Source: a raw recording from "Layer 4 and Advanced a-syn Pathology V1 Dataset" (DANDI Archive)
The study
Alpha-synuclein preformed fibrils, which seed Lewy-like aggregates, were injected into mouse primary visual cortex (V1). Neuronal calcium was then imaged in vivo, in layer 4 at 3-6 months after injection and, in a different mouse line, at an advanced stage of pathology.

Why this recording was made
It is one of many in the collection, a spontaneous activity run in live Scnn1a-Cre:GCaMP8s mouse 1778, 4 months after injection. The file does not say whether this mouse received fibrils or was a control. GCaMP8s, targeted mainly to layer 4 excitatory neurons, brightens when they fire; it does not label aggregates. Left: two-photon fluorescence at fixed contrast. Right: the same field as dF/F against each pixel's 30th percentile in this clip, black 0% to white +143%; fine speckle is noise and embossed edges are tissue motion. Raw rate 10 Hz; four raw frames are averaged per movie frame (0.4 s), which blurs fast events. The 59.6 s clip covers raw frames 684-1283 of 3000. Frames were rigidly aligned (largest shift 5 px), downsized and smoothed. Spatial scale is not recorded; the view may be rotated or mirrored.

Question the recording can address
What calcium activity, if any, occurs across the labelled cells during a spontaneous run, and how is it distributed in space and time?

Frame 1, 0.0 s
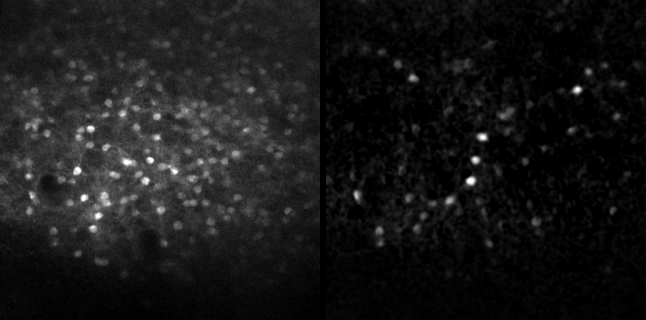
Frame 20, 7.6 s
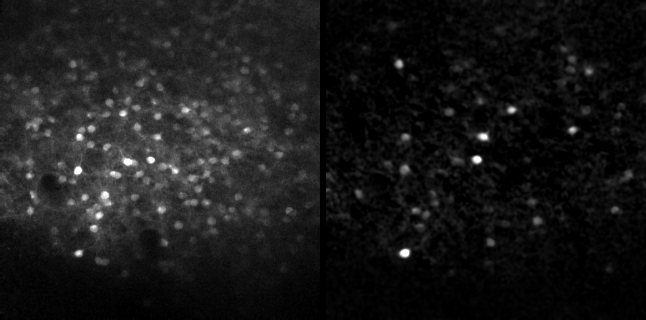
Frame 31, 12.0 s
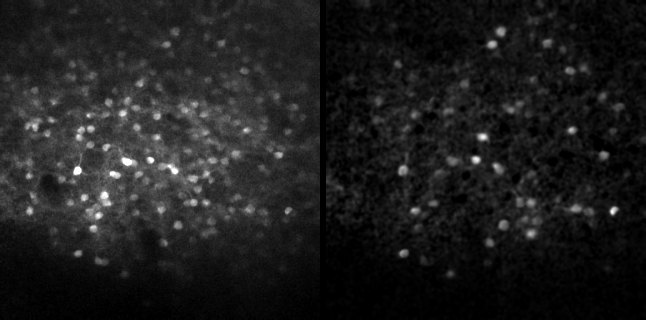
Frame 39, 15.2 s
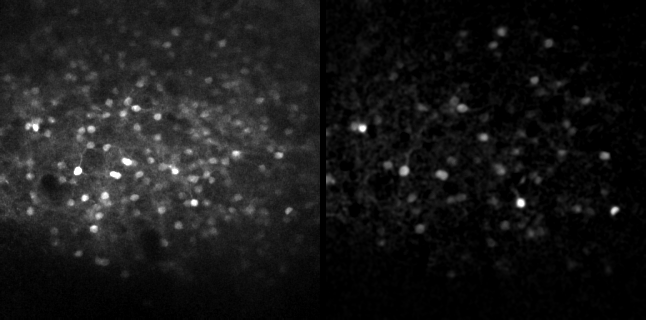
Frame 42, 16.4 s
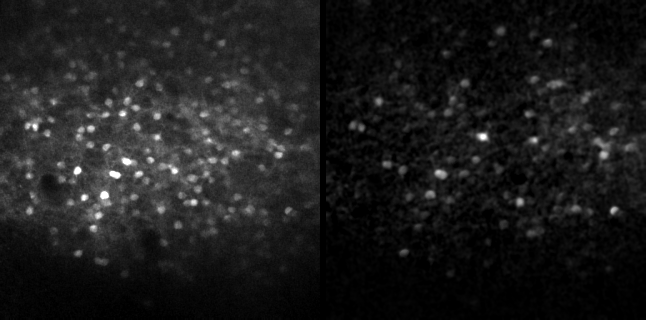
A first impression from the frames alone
A specific set of neurons seen in the first seconds returns near 54-60 s after being faint through most of the middle of the clip. Seen: at matching positions, the vertical lower-border pair, a left-edge soma just above the edge cell that burst at 28-50 s, a lower-central soma and a soma right of centre all stand out at 0.0-1.6 s. They are faint or absent in most sampled frames from 22 to 52 s and stand out again at 54.4-59.6 s. The upper of the two long-lasting central cells is also visible again at 56-57.6 s. Conversely, the mid-population cell that led for much of 22-53 s weakens after about 54 s. The changeover coincides with tissue motion near 53 s. Inference: either the imaging plane drifted away and snapped back, or a behavioural state changed, moving the brain and re-engaging a particular ensemble. Against a pure plane return, the other strong central cell of the first seconds does not return, and a central cell strong at 53.6-59.6 s was not prominent at the start.

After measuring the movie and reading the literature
Some early-active brain cells light up again later
In one mouse, 7 of 17 visual-cortex cells that glowed in the first seconds dimmed for about half a minute and brightened again when the tissue shifted near 53 s, but this recording cannot separate real firing from the effect of the tissue shift.

The cause cannot be settled here. The nearest available test of depth, regressing cells on the appearance of silent tissue, went against a pure activity reading: two components of this movie's silent structure explain 73% of the variance of the returning cells, against 25-32% for components borrowed from other movies, and no cell then still returns. The test is blunt. It also removes almost all cells that were active only early or only late, and generic slow curves often do the same. No z-stack and no running or pupil trace is supplied.

The pixel observation itself holds. Of 295 somata, 17 were raised early, 16 late and 7 in both, including the lower-left pair's lower cell and the lower-central, left-edge, right-of-centre and upper central cells. The pair's upper cell returns at 61% in direct traces but was not among the seven. The cells are at matching positions and visible as cell bodies throughout. Ten of the 17 early cells do not return.

The overlap exceeds independence (0.9) and two looser matched nulls (1.2), but not a strict match on peak activity (5.2-5.5, p about 0.2). Start and end share the most cells of any widely separated windows (4), yet whole-population similarity is near zero.

At about 53 s the tissue shifted by 3-4 px and the image blurred. Silent tissue then took a new configuration about equally unlike early and middle frames, so a clean snap back to the first plane is unlikely. A partial focal return is not excluded: silent contrasts correlate 0.04-0.30 between start and end, and one of two vessels recovers its early contrast. For activity speak the spread of onsets over two seconds and the selectivity of the change.

Processing matters. Averaging four raw frames blurs motion but cannot make half-minute changes; rigid alignment cannot correct tilt or depth; and the 60 s excerpt, a fifth of the run, makes start and end look special by choice of window. The percentile display is not responsible, since raw soma traces agree.

It was seen in 0 of 4 other movies, at low power. Partial recurrence of spontaneous groups in visual cortex is already described (PMC8376248), as is axial-motion artefact (PMC7318612). Nothing here bears on fibrils, as injection status is unknown. I read this as one partial return, probably ordinary activity mixed with tissue movement.

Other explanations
1. Focus, tilt or tissue-position change as the main cause: about 30%; as a contributor, more likely than not.
For: the silent-structure regression; early-versus-mid and late-versus-mid silent contrasts correlate 0.04-0.30, against -0.01 to 0.08 for 10-15 s; contrast at one vessel goes 0.909, 0.851, 0.908; sharpness falls at 53-57 s; the bottom strip goes 14.5, 13.8, 15.2.
Against: the silent return is below persisting-state controls (0.47-0.67) and active pixels (0.56); the second vessel does not follow; onsets are staggered; 10 of 17 early cells do not return.

2. Exact return of the early imaging plane: about 5%. Same counter-evidence, and silent structure steps to a new state.

3. Chance overlap among a few very active cells: about 20% as the reason for the overlap (it can hold together with real activity). 7 against 5.2-5.5 under the strict null, but against 1.2 under two looser matchings.

4. Display baseline: rejected. Raw soma fluorescence shows the same.

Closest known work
- PMC8376248 (passages opened): nearest. Spontaneous two-photon imaging in awake mouse visual cortex; coactive groups reappear and only part of the active cells recur. Differs: layer 2/3, minutes to weeks, many repeats. What is left as new is only one partial recurrence within a minute in a layer 4-targeted line.
- PMC5030095 (passages opened): running modulates V1 cells including layer 4, depending on context; excitatory cells largely unresponsive in darkness. Differs: locomotion measured, no recurrence question.
- PMC7318612 (passages opened): axial shifts of several microns can mimic activity, chiefly in boutons; larger structures change less. The relevant artefact precedent.
- PMC8643497 (passages opened): fibril-seeded mice, layer 2/3 somatosensory cortex, raised spontaneous and whisking-related activity. Differs in area, layer and question.

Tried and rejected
- Regression on silent structure: abolishes the return but also nearly all other early and late elevation, so it cannot decide.
- Whole-population split-half contrast correlation: 0.39 and 0.27, not above its circular-shift null (mean 0.34), which is inflated because shifting makes the two windows adjacent.
- Jitter as a running proxy: r 0.66, but p 0.12, absent at 22-53 s (-0.14), and the set was chosen on the same windows.
- Dark bottom-edge pixels as a shift measure: confounded with brightness, replaced by flat-row counts.
- First silent mask carried halos of active cells; stricter masks used after.
- Post-alignment blockwise shifts at most 0.25 px, so lateral misregistration does not explain soma-scale change.

